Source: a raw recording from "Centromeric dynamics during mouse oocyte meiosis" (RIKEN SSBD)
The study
Confocal time-lapses of live mouse oocytes follow SUMO, PIAS ligases (a family of SUMO E3 ligases), Sgo2 and PP2A at centromeres, and centromeric cohesion, during meiosis.

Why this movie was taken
It is one of a set in which mEGFP fusions of PIAS1, PIAS2, PIAS3 or PIAS4 were each expressed in oocytes, apparently to compare where the family members are found. The caption gives PIAS1 here; the file name says only "PIAS". No drug or other treatment is recorded. Left panel: fluorescence, maximum projection of 17 planes 1.5 µm apart, so depth is lost and overlapping signals may lie at different heights. Green is the mEGFP fusion; magenta is not named and is probably H2B-mCherry (chromosomes). Right panel: transmitted light, middle plane only. 220 frames, about 3.03 min apart, 0 to 663.3 min; 0.166 µm per pixel, each panel 43 µm wide. The meiotic stage at the first frame is not recorded. Whole-field jumps are probably microscope re-centring. Images are smoothed, gamma 0.8, with fixed contrast per channel; bleaching is uncorrected. The recording was not selected for any event.

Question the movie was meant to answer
Where is mEGFP-PIAS1 in the oocyte relative to the chromosomes, and does its distribution change over time?

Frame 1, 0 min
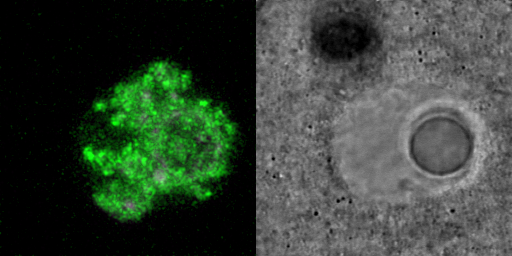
The oocyte is in prophase I arrest, with its nucleus, the germinal vesicle, still intact: transmitted light shows a smooth nucleoplasm about 25 µm across, set off from granular cytoplasm and holding one round nucleolus about 10 µm wide. Inside are homologous chromosomes paired as bivalents, held together by crossovers and arm cohesion. From other work, low CDK1 activity maintains this arrest; when CDK1 rises, the envelope breaks down, chromosomes condense and a spindle assembles over several hours. Separase then cleaves arm cohesin, while Sgo2–PP2A protects centromeric cohesin so that sister chromatids stay joined until meiosis II. PIAS1 promotes attachment of SUMO to target proteins, so its position suggests where this modification could be directed, though it does not measure activity.

mEGFP-PIAS1 is now strongly nuclear, with almost none detectable in the cytoplasm. It spreads unevenly over broad, lobed territories and gathers in brighter clumps, several near the nuclear edge, leaving parts of the nucleoplasm faint. The weak presumed H2B signal lies within these territories, suggesting association with chromatin, but projection prevents proof of contact. The clumps might be pericentromeric heterochromatin or other nuclear bodies; no centromere marker distinguishes them. The test is whether PIAS1 stays with chromosomes if the nucleus breaks down.

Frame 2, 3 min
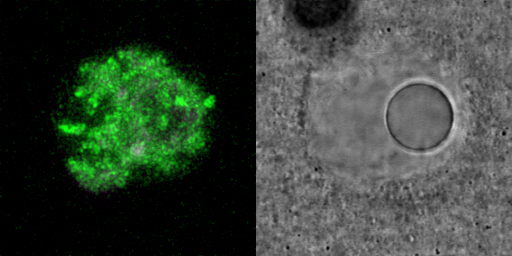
The oocyte remains in prophase I, with its nuclear compartment still closed to PIAS1: mEGFP-PIAS1 fills the nucleus and the cytoplasm around it stays almost empty. This argues against envelope breakdown so far, since a freely diffusing nuclear pool would be expected to spill out within minutes once the barrier opened. The nucleolus is also still whole and round, whereas from other work it disperses around breakdown.

PIAS1 keeps its broad lobed pattern, and the brightest presumed H2B patch holds its place among the lobes after the field jump, so the large-scale chromatin layout appears stable. New bright PIAS1 clumps near the nucleolus, and a fainter upper lobe, need not mean redistribution: the sharper nucleolar rim suggests the focal height also shifted, so the stack may sample different chromatin. The nuclear border looks less even, but that focus change prevents reading it as early envelope remodelling.

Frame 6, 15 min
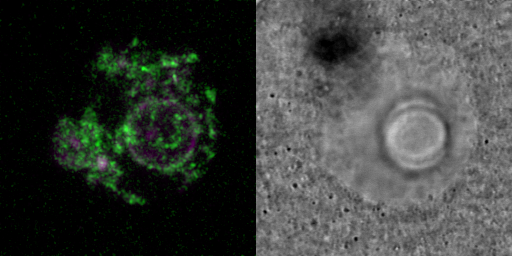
The oocyte's nuclear contents are thinning into separate PIAS1-bearing masses while the nucleus persists, a pattern that fits early chromatin condensation as meiosis resumes. The broad mEGFP-PIAS1 haze is still present at 6 min, opens up by 9 min and fades most clearly by 12–15 min, leaving patches around empty nucleoplasm. The smooth nuclear border and round nucleolus argue against completed envelope breakdown.

A shell containing PIAS1 and presumed H2B now stands out around the nucleolus, indicating perinucleolar chromatin. From other work, this "surrounded nucleolus" arrangement marks fully grown oocytes competent to resume meiosis; it was probably present earlier but hidden by the haze. The PIAS1 patches inside the ring probably lie on the nucleolus's upper or lower surface.

Loss of unbound PIAS1 through an increasingly leaky envelope could contribute, because the much larger cytoplasm would dilute it below detection. Focus drift may also have removed some chromatin from the stack, so the fading cannot be taken as protein loss.

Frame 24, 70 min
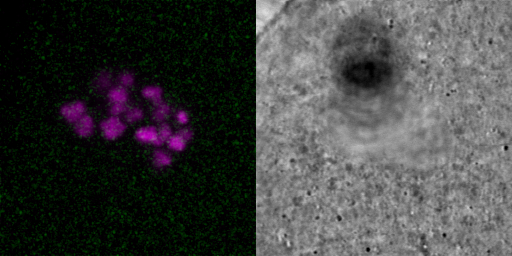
The oocyte has resumed meiosis: its germinal vesicle breaks down between 15 and 24 min, when the nuclear border, the nucleolus and the perinucleolar chromatin shell are all lost. Focus has shifted, but the chromatin change in projection makes a purely optical loss unlikely.

mEGFP-PIAS1 is still patchy on chromatin at 24 min but almost undetectable there by 33 min, so most of it does not stay with the condensing chromosomes. Envelope opening would dilute the free pool some thirtyfold; chromatin-bound PIAS1 probably detaches too, perhaps through CDK1-driven phosphorylation or compaction. Faint signal later rises in the cytoplasm but not outside the oocyte, fitting dispersal, though new synthesis or autofluorescence could contribute. Chromosomal PIAS1 below detection remains possible.

Presumed H2B meanwhile compacts from a merged mass into about 15 brighter bodies by 70 min, probably bivalents, with some of the expected 20 overlapping. They remain scattered in a granule-poor zone, where a spindle may be assembling, unlabelled here.

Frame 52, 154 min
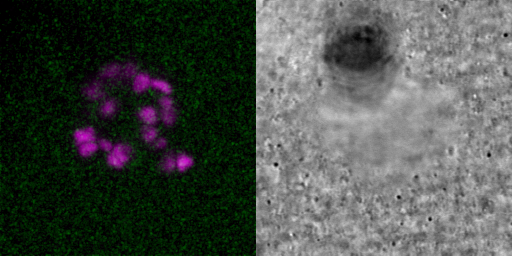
The oocyte is moving into prometaphase I: its bivalents stop being a loose heap and spread out around a chromosome-poor core. At 85 min they form two crowded groups; by 112 min they have moved apart, and from 127 to 154 min most lie in an uneven ring about 20 µm across. In other mouse oocyte studies, microtubules form a ball after envelope breakdown and push chromosomes to its surface, a belt-like arrangement that precedes alignment. A similar unlabelled spindle probably fills the core here, within the granule-poor zone. The few bodies inside the ring may sit on its upper or lower surface, since depth is lost.

Bivalents keep shifting and regrouping, with no metaphase plate or segregation, so stable bipolar attachment is probably still to come.

mEGFP-PIAS1 remains diffuse in the cytoplasm and rises slowly, showing no detectable enrichment on chromosomes or in the presumed spindle region. Condensation and chromosome movement have therefore not brought back visible chromosomal PIAS1.

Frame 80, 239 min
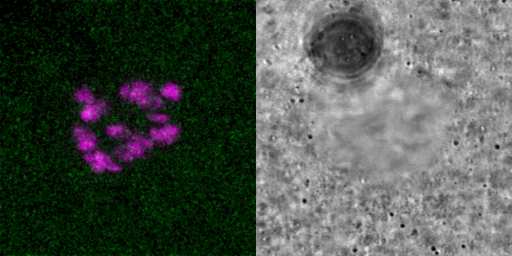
The oocyte is still in prometaphase I, more than three and a half hours after nuclear breakdown, and its bivalents are rearranging without yet aligning. The lone bivalent well outside the ring at 154–170 min is no longer isolated there by 182 min. The ring then loses its outline as bivalents appear across its centre, and by 239 min they form several groups around open gaps, in an area only slightly smaller than before (about 18 by 15 µm). A projection cannot separate movement into the core from rotation of the whole array.

From other mouse oocyte work, kinetochores make and lose many microtubule attachments before stable bi-orientation, as Aurora kinases correct errors; that probably drives this reshuffling. The persistent granule-poor zone, which now encloses nearly all the chromosomes, fits a developing spindle, but its poles and axis cannot be seen.

mEGFP-PIAS1 stays diffuse, with no lasting enrichment on chromosomes, so its dispersal persists through prolonged prometaphase.

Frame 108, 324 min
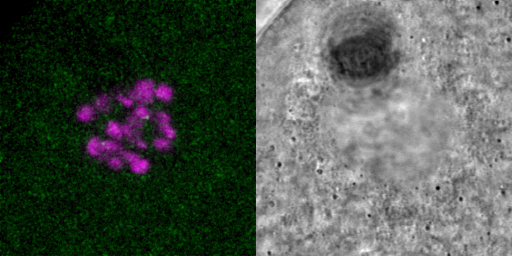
The oocyte is still in prometaphase I about five hours after nuclear breakdown. Its bivalents keep reshuffling over an area of about 17 by 16 µm, within the granule-poor zone, without forming a plate. Between 267 and 297 min several bivalents look elongated and roughly parallel, as would fit spindle forces stretching homologous centromeres toward opposite poles. By 324 min that order is less clear, so bi-orientation was probably partial or short-lived, unless the array turned relative to the projection.

The array's centre comes slightly nearer the oocyte edge, from about 28 µm at 279–294 min to 26 µm at 324 min. It lay about 24 µm from that edge just after nuclear breakdown and receded to 28 µm or more by about 150 min, so this small return cannot by itself be called migration. In other mouse oocytes, actin moves the spindle toward the cortex before anaphase, and this could be its start, but focus also changed around 282 min and another plane could show a nearer edge.

mEGFP-PIAS1 remains mainly cytoplasmic and is dark outside the oocyte. Faint specks are now roughly ten times denser over chromosomes than over cytoplasm, which noise alone would not explain, but most are gone a frame later. Weak, transient binding is therefore likely, without stable recruitment.

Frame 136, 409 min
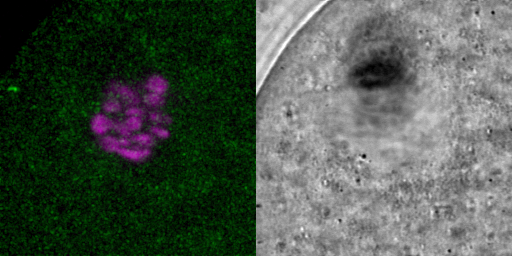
The oocyte draws its chromosomes into a tighter array and probably moves them toward the cortex, with no segregation resolved. Bivalents form a rosette with an open centre at 339–351 min; from 366 to 394 min they fill that centre, and by 409 min the array measures about 13 by 15 µm, with one large bright body or cluster still jutting from its edge. Such crowding fits spindle forces bringing bivalents toward alignment. A plate viewed along the spindle axis could also look like a filled disc, so the earlier absence of a plate in projection does not exclude alignment along the depth axis.

The array's centre nears the oocyte edge steadily, from about 26 to 21 µm, now closer than at any earlier time the edge was visible. This makes a real case for actin-driven migration, although tilt or focus could contribute.

mEGFP-PIAS1 stays mostly diffuse in the cytoplasm. Bright specks remain several times denser over chromosomes than over cytoplasm; most vanish within a frame, but one pair stays on a bivalent from 370 to 379 min. This supports weak, short-lived chromosomal binding in late meiosis I, still far from stable recruitment. A bright speck near the oocyte edge at 409 min is unidentified.

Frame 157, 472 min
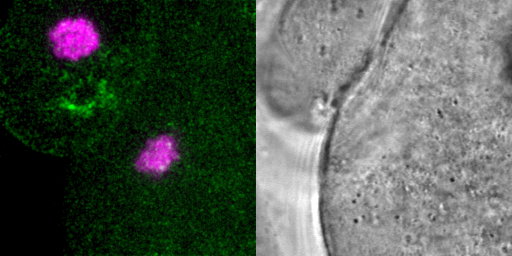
The oocyte completes anaphase I and forms its first polar body. Bivalents are still together at 418 min; the array stretches to about 20 µm at 421 min, and two chromosome sets stand 14 µm apart at 424 min and 21 µm apart by 430 min, so separase probably cleaved arm cohesin at about 418–421 min. Each set then compacts; by 472 min one lies in the polar body, beyond a visible boundary, while the other stays in the oocyte, about 9 by 7 µm, with no sign of a nucleus reforming. This confirms that the approach to the cortex preceded division.

mEGFP-PIAS1 forms a few foci on the retained chromosomes as the sets part (424–430 min) and repeated ones from about 442 min, strongest at 451–463 min along the side away from the polar body. Mouse centromeres lie at chromosome ends and lead toward the pole, so these may be centromeric, but no centromere marker confirms it. The polar-body set shows no foci above background even at 424–433 min, when the cytoplasm around it is nearly as rich in PIAS1 as the oocyte's, so low supply does not explain the start of this difference. Its brighter H2B without foci also argues against bleed-through. The difference is not general: in a sister oocyte expressing PIAS1, both sets carry foci at anaphase. Cytoplasmic PIAS1 in this polar body then drops to roughly half the oocyte's by 472 min, by leakage or turnover.

PIAS1 signal also brightens along the furrow from about 430 min, becoming a partial ring by 472 min. A PIAS2 oocyte shows a similar ring, so it is not particular to PIAS1 and may be folded cortex summed by projection.

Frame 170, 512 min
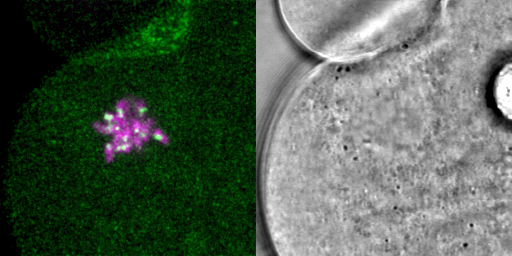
The oocyte is entering meiosis II without rebuilding a nucleus, and its retained chromosomes now carry strong mEGFP-PIAS1 foci. The compact set loosens from about 9 by 7 µm at 472 min to roughly 11 by 10 µm, with separate bodies, probably sister-chromatid pairs, projecting from its edge. Rising CDK1 and a new, unlabelled spindle probably drive this spreading.

PIAS1 foci stay weak until about 485 min, become distinct by 491 min and are brightest at 506–512 min, when ten or more are visible. Their persistence and contrast with surrounding chromatin now support real recruitment. One or a few per body would fit pericentromeric chromatin, where remaining cohesin is expected, though no centromere marker proves it. Meiosis I prometaphase showed only rare, short-lived specks on equally condensed chromosomes, so condensation alone does not explain recruitment.

The polar-body set shows no clear foci before leaving view, and its cytoplasm keeps losing PIAS1, to about a third of the oocyte's signal by 491 min while the oocyte's holds or rises. The polar body is therefore losing its soluble pool although its chromatin stays bright and its cytoplasm looks smooth. Between the cells, the partial ring shrinks to a streak, still faintly visible at 491 min, and then merges into the broad boundary signal, which may be overlapping cortex.

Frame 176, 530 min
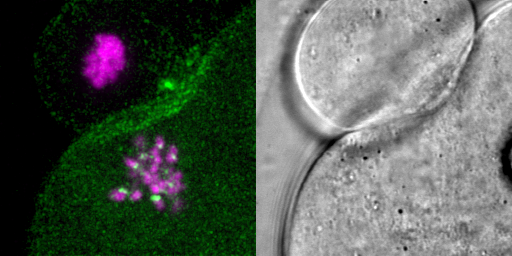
The oocyte is in prometaphase II: its retained chromosomes become individually resolved but form no plate. By 524–527 min many stand out as separate ovals or short rods, probably joined sister-chromatid pairs, in a loose array about 13 µm across, little wider than before. Continued compaction and pushing by a new, unlabelled spindle probably separate them. The gap between the array and the polar-body boundary narrows gradually from about 7 to 4 µm, which could be movement toward the cortex or rotation in projection.

mEGFP-PIAS1 foci persist, and on several outlying bodies they sit at one end, often facing the array's interior. Mouse centromeres are near-terminal, so this strengthens a pericentromeric reading. Foci look fewer at 530 min, possibly through focus.

The polar-body chromatin returns to view compact, bright and without clear foci, in cytoplasm now nearly empty of PIAS1. So little protein would limit recruitment now, but the set already lacked foci when its supply was close to the oocyte's, so a different cell-cycle state or loss of binding sites may also matter. A bright PIAS1 spot recurring beside the boundary may be a midbody remnant.

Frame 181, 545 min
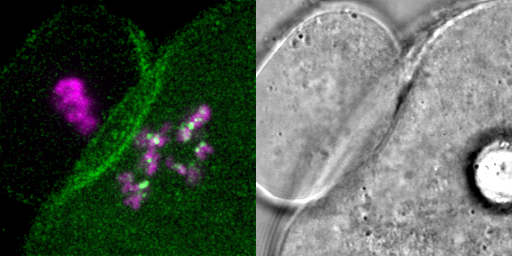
The oocyte stays in prometaphase II, and its sister-chromatid pairs move outward to surround a chromosome-poor core. The array is still filled at 536 min, opens at 539 min and by 545 min is a broken ring of clusters about 15 by 18 µm across. This resembles the prometaphase I ring, so an unlabelled meiosis II spindle is probably pushing chromosomes to its surface. Rotation may contribute: the oocyte–polar body boundary turns, both chromosome sets draw nearer to it, and the polar-body chromatin looks longer and narrower. The narrowing gap therefore cannot be taken as cortical migration.

mEGFP-PIAS1 foci travel with the chromosomes throughout. Several are now paired, or lined up within one cluster, as sister or neighbouring pericentromeres might be. The polar-body set still has no clear foci.

PIAS1 at the boundary resolves into two edges joined by a fainter band, favouring a tilted contact surface between two cortices. The possible midbody spot weakens after 533 min and is no longer distinct by 542 min.

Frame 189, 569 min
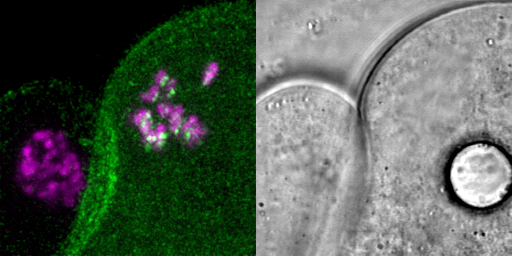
The oocyte remains in prometaphase II, and its sister-chromatid pairs fill the core they had surrounded. The ring survives at 548 min, but by 554 min separate bodies spread across about 17 by 21 µm. From 560 to 569 min most gather into a cluster about 13 µm across, leaving one pair several micrometres away. Unlabelled spindle microtubules probably drive this capture and gathering, as in prometaphase I, but no plate is evident and the cell is still turning, which changes the projected outline.

mEGFP-PIAS1 foci persist on most bodies through both spreading and gathering, so recruitment does not depend on one arrangement; the isolated pair shows only weak signal.

The polar-body chromatin broadens from a bar into a mottled disc about 12 µm across. The earlier narrowing may therefore have been an edge-on view, but the new clumps and gaps also suggest loosening or partial decondensation. PIAS1 does not accumulate there, unlike in the germinal vesicle, so a reformed, importing nucleus is unproven, especially with so little PIAS1 available.

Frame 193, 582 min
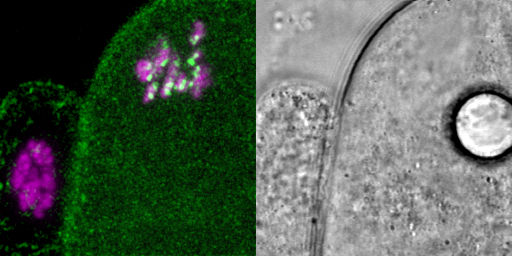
The first polar body undergoes an abrupt collapse, most likely degeneration, while the oocyte stays in prometaphase II. At 575 min its cytoplasm is still fairly smooth; by 578 min it is coarsely granular, its outline has shrunk and mEGFP-channel signal is patchy along its rim and around the chromatin. Such a sudden step suggests lost membrane integrity and aggregating cytoplasm. Its cytoplasm was already almost empty of PIAS1 beforehand, so protein had been lost well before the visible collapse, and the patches may be clumped residue or autofluorescence rather than recruitment. Its chromatin narrows from about 11 to 8 µm without shortening, as a denser mass, which fits squeezing or shrinkage, though turning may add to it. The adjoining oocyte cortex straightens, perhaps because the polar body no longer presses into it.

In the oocyte, the outlying sister-chromatid pair nears the main cluster, as spindle capture would produce. From 572 min it carries a PIAS1 focus facing that cluster, so its earlier weak signal was probably a matter of focus or orientation. The other foci persist, many at chromosome ends, but no clear plate forms.

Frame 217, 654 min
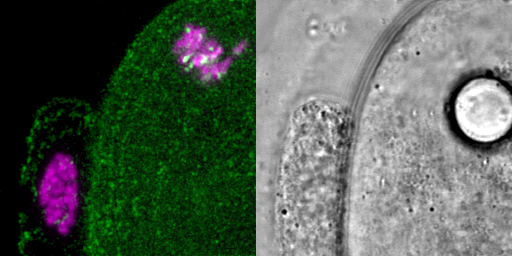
The oocyte gathers its sister-chromatid pairs into a tighter array, probably as it approaches metaphase II. The outlying pair merges with the cluster between 582 and 606 min, as expected of spindle capture. The array stays about 10–12 µm across until 630 min; by 642–654 min most chromatin forms a slanting band roughly 11 by 6 µm, with one body lying off it from about 639 min. This could be a plate seen nearly edge-on, but two uneven groups and the stray body argue against finished alignment. No anaphase II is seen.

mEGFP-PIAS1 foci persist throughout: ten to fourteen are separable at 618–633 min and seven to eleven at 642–654 min, with the brightest as strong as before. The small fall accompanies a more compact array, so overlap or a focus change around 630 min explains it more simply than PIAS1 leaving as chromosomes align. Cytoplasmic signal does not fall either.

The polar body stays shrunken and granular, and its chromatin dense. Small PIAS1-channel patches over that chromatin are no denser than in the surrounding polar-body cytoplasm, so they show no recruitment, and degeneration remains the best reading.

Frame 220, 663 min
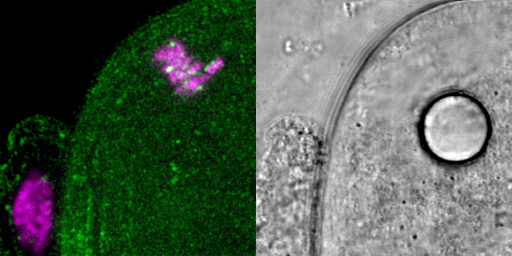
The oocyte remains in late prometaphase II, with most sister-chromatid pairs held in a band of about 11 by 6 µm and one rod-shaped body still projecting from its end. That rod stays at the band's end from 654 to 663 min, touching it at 660 min without being drawn in, so alignment looks incomplete. The band lies roughly perpendicular to the nearby cortex; if it is a plate seen edge-on, the unlabelled spindle would lie parallel to the cortex, as in other mouse metaphase II oocytes. No anaphase II occurs.

mEGFP-PIAS1 foci vary between frames but about ten remain separable at 657–663 min. At 663 min the rod carries a focus at its band-facing end, fitting a near-terminal centromere. The polar-body chromatin still shows no foci beyond the patches scattered through its cytoplasm.

Overall, PIAS1 is nuclear in prophase I, disperses after breakdown, touches meiosis I chromosomes only as sparse, brief specks, and gathers as discrete, probably pericentromeric foci on the retained chromosomes from anaphase I onward, persisting through meiosis II. A fusion's position cannot show whether it is modifying targets there.

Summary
A mouse oocyte pairs homologs as bivalents, separates them in meiosis I, and keeps sister chromatids joined for meiosis II. This one began in prophase I, with mEGFP-PIAS1 concentrated in the germinal vesicle. Chromatin condensed by 9–15 min, and the nucleus broke down between 15 and 24 min. PIAS1 lost visible chromosomal enrichment by 33 min and became diffuse in the cytoplasm.

Bivalents formed a ring around a chromosome-poor core by 154 min, reshuffled for hours, then tightened while their centre moved from about 26 to 20 µm from the oocyte edge (324–418 min); an unlabelled spindle probably drove this. Anaphase I began at about 421 min, the sets were apart by 424 min, and the first polar body formed.

The oocyte entered meiosis II without rebuilding a visible nucleus. A few PIAS1 foci appeared on retained chromosomes at 424–430 min, recurred from about 442 min and became distinct from 491 min. Sister-chromatid pairs spread, then gathered into an incompletely aligned band by 642–663 min, without anaphase II. The polar body lost most of its cytoplasmic PIAS1 by about 530 min and collapsed between 575 and 578 min.

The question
The movie largely answers it. Distribution clearly changes: PIAS1 is nuclear, overlapping chromatin territories, at 0–15 min; diffuse from 33 min through prometaphase I, with only sparse, short-lived chromosomal specks after about 200 min; then in chromosomal foci from anaphase I, strong by 491–512 min and still present at 545 and 663 min.

The foci's finer location is less certain. Many sit at chromosome ends, suggesting pericentromeres, but no centromere marker confirms this. The timing is not fixed either: in a sister oocyte expressing PIAS1, foci build up over about 100 min before anaphase I. A fusion cannot establish endogenous PIAS1's normal behaviour, its activity or how PIAS family members differ.

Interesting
1. PIAS1 foci strengthen greatly around anaphase I but are not exclusive to meiosis II (fairly confident). Late meiosis I chromosomes here carry specks five to fifteen times denser than cytoplasm, and a sister oocyte has clear foci before anaphase. A fall in CDK1 is therefore not strictly required; growing protein supply or new binding sites could contribute. Test with centromere co-labelling, endogenous tagging, varied expression and timed CDK1 or phosphatase inhibition.

2. Only retained chromosomes show clear foci here, although both sets came from one division. The polar-body set already lacked them at 424–433 min, when PIAS1 around it was near the oocyte's level, so low supply is not the whole cause. Yet a sister oocyte has foci on both sets at anaphase, so the early difference may be chance, weak detection or depth (tentative). Compare expression levels and CDK1 activity in both cells across several oocytes.

3. The polar body is large, at least 30 µm long at 545 min; it loses PIAS1 for over an hour, then abruptly shrinks and becomes granular. In other mouse oocytes, failed spindle migration after anaphase onset threatens the division's asymmetry (PMC6168559). A PIAS2 oocyte also forms a large polar body, so PIAS1 need not be the cause. Early leakage followed by membrane failure could explain the collapse (tentative, and imaging stress is possible). Test with spindle and actin labels, a viability dye, and uninjected or less-illuminated controls.

